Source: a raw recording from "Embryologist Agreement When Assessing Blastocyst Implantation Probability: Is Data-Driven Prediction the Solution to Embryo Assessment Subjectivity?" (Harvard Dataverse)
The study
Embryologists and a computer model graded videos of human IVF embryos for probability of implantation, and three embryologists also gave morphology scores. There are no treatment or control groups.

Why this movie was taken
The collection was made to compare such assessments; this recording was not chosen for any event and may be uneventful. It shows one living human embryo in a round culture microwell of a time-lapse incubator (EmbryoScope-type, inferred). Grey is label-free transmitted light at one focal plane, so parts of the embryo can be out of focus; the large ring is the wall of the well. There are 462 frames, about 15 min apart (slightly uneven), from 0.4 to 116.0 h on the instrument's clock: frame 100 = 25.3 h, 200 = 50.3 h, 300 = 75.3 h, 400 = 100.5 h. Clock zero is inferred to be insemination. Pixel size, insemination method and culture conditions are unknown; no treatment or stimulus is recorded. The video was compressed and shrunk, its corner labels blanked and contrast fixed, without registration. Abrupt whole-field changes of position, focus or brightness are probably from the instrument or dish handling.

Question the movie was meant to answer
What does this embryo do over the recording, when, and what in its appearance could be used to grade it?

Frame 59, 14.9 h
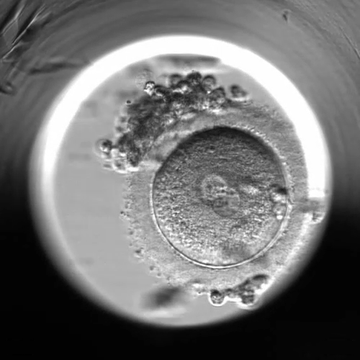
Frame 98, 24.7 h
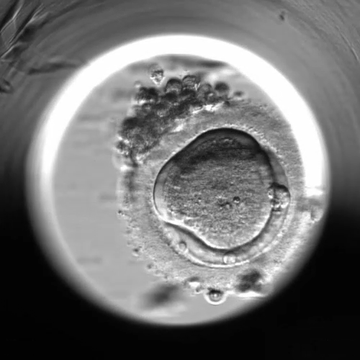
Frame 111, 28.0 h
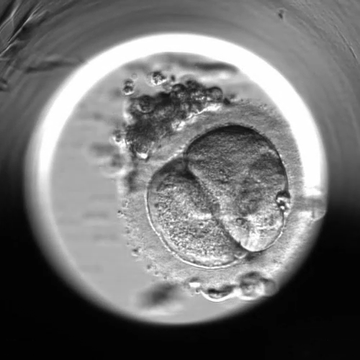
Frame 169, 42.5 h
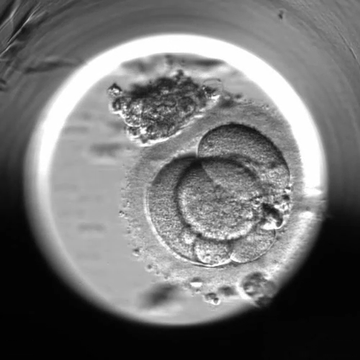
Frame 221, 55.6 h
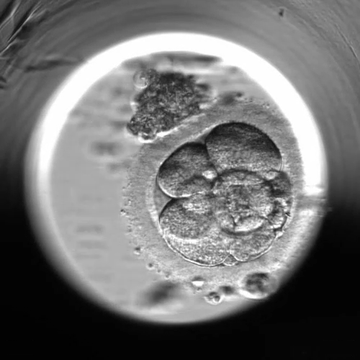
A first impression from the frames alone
Division attempts keep a fairly regular rhythm if counted from the first cortical deformation, although the furrows fail or wander. Seen: pronuclei are gone at 20.7 h, the cortex deforms at 23.2 h, both main cells attempt division at 33.2-34.0 h, and the large cells divide at 44.5-46.3 h. Counted from 23.2 h the intervals are about 10 h and 12 h. The oddly short 6.5 h cycle in the earlier notes appears only if counting starts from the first stable furrows. The cell whose furrow regressed still divides with the others about 12 h later. Inference: the CDK1 mitotic oscillator probably ran on time while cytokinesis lagged, so short S phase need not be invoked and completed furrowing does not appear to gate the next mitosis. Uncoupling of this kind is known in other early embryos; here it would change how cleavage timings are scored.

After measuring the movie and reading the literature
Embryo keeps division rhythm although furrows fail
A human IVF embryo took more than four hours of shape changes to settle into two cells, yet began its second division about 10 hours after the first furrow, close to three other embryos, so timing from the settled two-cell stage makes its next cell cycle look falsely short.

What is missing comes first. Nuclei re-forming on schedule, at 24-27 h, could not be shown in this embryo or in the second irregular one, and the comparison across 143 recordings was not possible. The claim is therefore about visible division timing, in four embryos, two of them irregular.

This embryo makes a poor job of its first division but loses little time. Pronuclei are gone at 20.7 h, and at 23.2 h it pinches into two lobes, as clean dividers do. The lobes round up again, a three-lobed furrow forms, one furrow disappears, and two smooth main cells exist only at about 27.7 h. The second round still begins at 33.0 h. One cell splits; the left cell furrows, sheds small bodies and refills as one cell. All three large cells divide at 44.5-46.5 h, the left one about 12.3 h after its failed attempt.

From first furrow to second round takes 9.8 h here and 11.0, 10.2 and 11.5 h in the three other movies. From the settled two-cell stage it takes 5.3 h here, against 9.5 and 10.8 h in the two clean dividers. The irregular THWI_265 reshapes for hours without a definable two-cell stage, yet starts its second round 11.0 h after its first furrow. The observation holds. Against a strictly normal pace, this embryo is shortest or equal shortest on every interval measured.

The interpretation is partly supported. In these two embryos a stable first furrow does not appear to gate the next round. The left cell's nucleolus-like specks vanish between 31.5 and 31.7 h, before its failed furrow, suggesting real mitosis. Secure nuclear signs after the first division appear only at about 28-29.7 h, so a longer first mitosis with a shorter interphase remains possible. CDK1 and S phase are inference.

The effect is visible on single raw frames; averaging was used only for nuclei. A single focal plane may shift a mark by some frames, not by hours.

The principle is known. Mouse embryos lacking non-muscle myosin keep attempting cleavage (PMC8096435), and human parthenotes with failed cytokinesis start the furrow on time and finish late (PMC5484709). Cleavages are commonly timed at completion (PMC9356443). What is left is a human example with measured intervals, and a caution: completion-based timing can manufacture a short second cycle. The source paper was not readable.

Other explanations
1. Longer first M phase and a compressed interphase (about 25%). For: convincing nuclear signs span only about 28-31.7 h here, against about 29.5-37.5 h in SDYT_1492; M phase is longer in human haploid parthenotes with failed cytokinesis (PMC5484709); the main intervals are slightly short. Against: the furrow comes at the usual time after pronuclear loss; nuclei could be hidden by movement and focus at 24-28 h.
2. Multipolar first mitosis with one of three furrows fusing. Compatible with the main explanation and suggested by the lobes at f104-108; spindles are not visible, so untested.
3. The left cell's episode at 34 h was ruffling, not mitosis (about 10%). Against: its specks vanished first and it divided a full cycle later.
4. Display, focus or handling artefact (below 3%). Events were read on raw single frames as well as contrast-enhanced ones; they are cell-specific, persist for many frames and appear in registered frame differences. One focal plane could hide part of a furrow and shift the 'settled' time by some frames, but not by 4 h. Three-frame averaging was used only for nuclei, and could blur moving ones.

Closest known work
NEAREST: PMC8096435 (opened at passages), mouse Myh9/Myh10 mutants. Single-celled embryos make repeated cleavage attempts at 10-20 h intervals, read by the authors as a still-operating cell cycle; the preimplantation programme carries on without division. Same principle. Differs: mouse, myosin loss, and lengthened cycles.
- PMC5484709 (opened at passages), human haploid parthenotes: failed cytokinesis with furrow onset on time (3.9 vs 3.8 h after pronuclear loss) and late completion (1.95 vs 0.7 h). Differs: parthenotes; no next-cycle interval in the passages read.
- PMC9356443 (opened at passages): reverse cleavage in human embryos; times every cleavage at completion, the convention that produces the short interval here.
- PMC4831697 (opened at passages): second cycle median 11.8 h in normally dividing 5-8-cell embryos; cycle about 10-12 h.
- PMC5081708 (opened at passages): human cycle lengths; embryos with blastomere fusion excluded.
- PMC13218983, PMC5575028, PMC9528162, PMC554097 (not opened; openings only).
LEFT AS NEW: only the measured intervals in 2 irregular human IVF embryos and the consequence for scoring. The search was limited to open papers.

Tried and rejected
- Three-frame averaging to date nuclear re-formation at 24-28 h: inconclusive.
- Looking for nuclei in THWI_265 between first and second rounds: not readable.
- Texture score for nuclei: sees pronuclei and left-cell specks but misses the visible nucleus in SDYT_1492; negatives not used.
- Motion threshold as the sole third-round timer: triggers before the visible division, e.g. 43.0 vs 44.5 h in the main movie and 50.9 vs 52.9 h in SDYT_1492.
- A settled two-cell time for THWI_265: none definable.

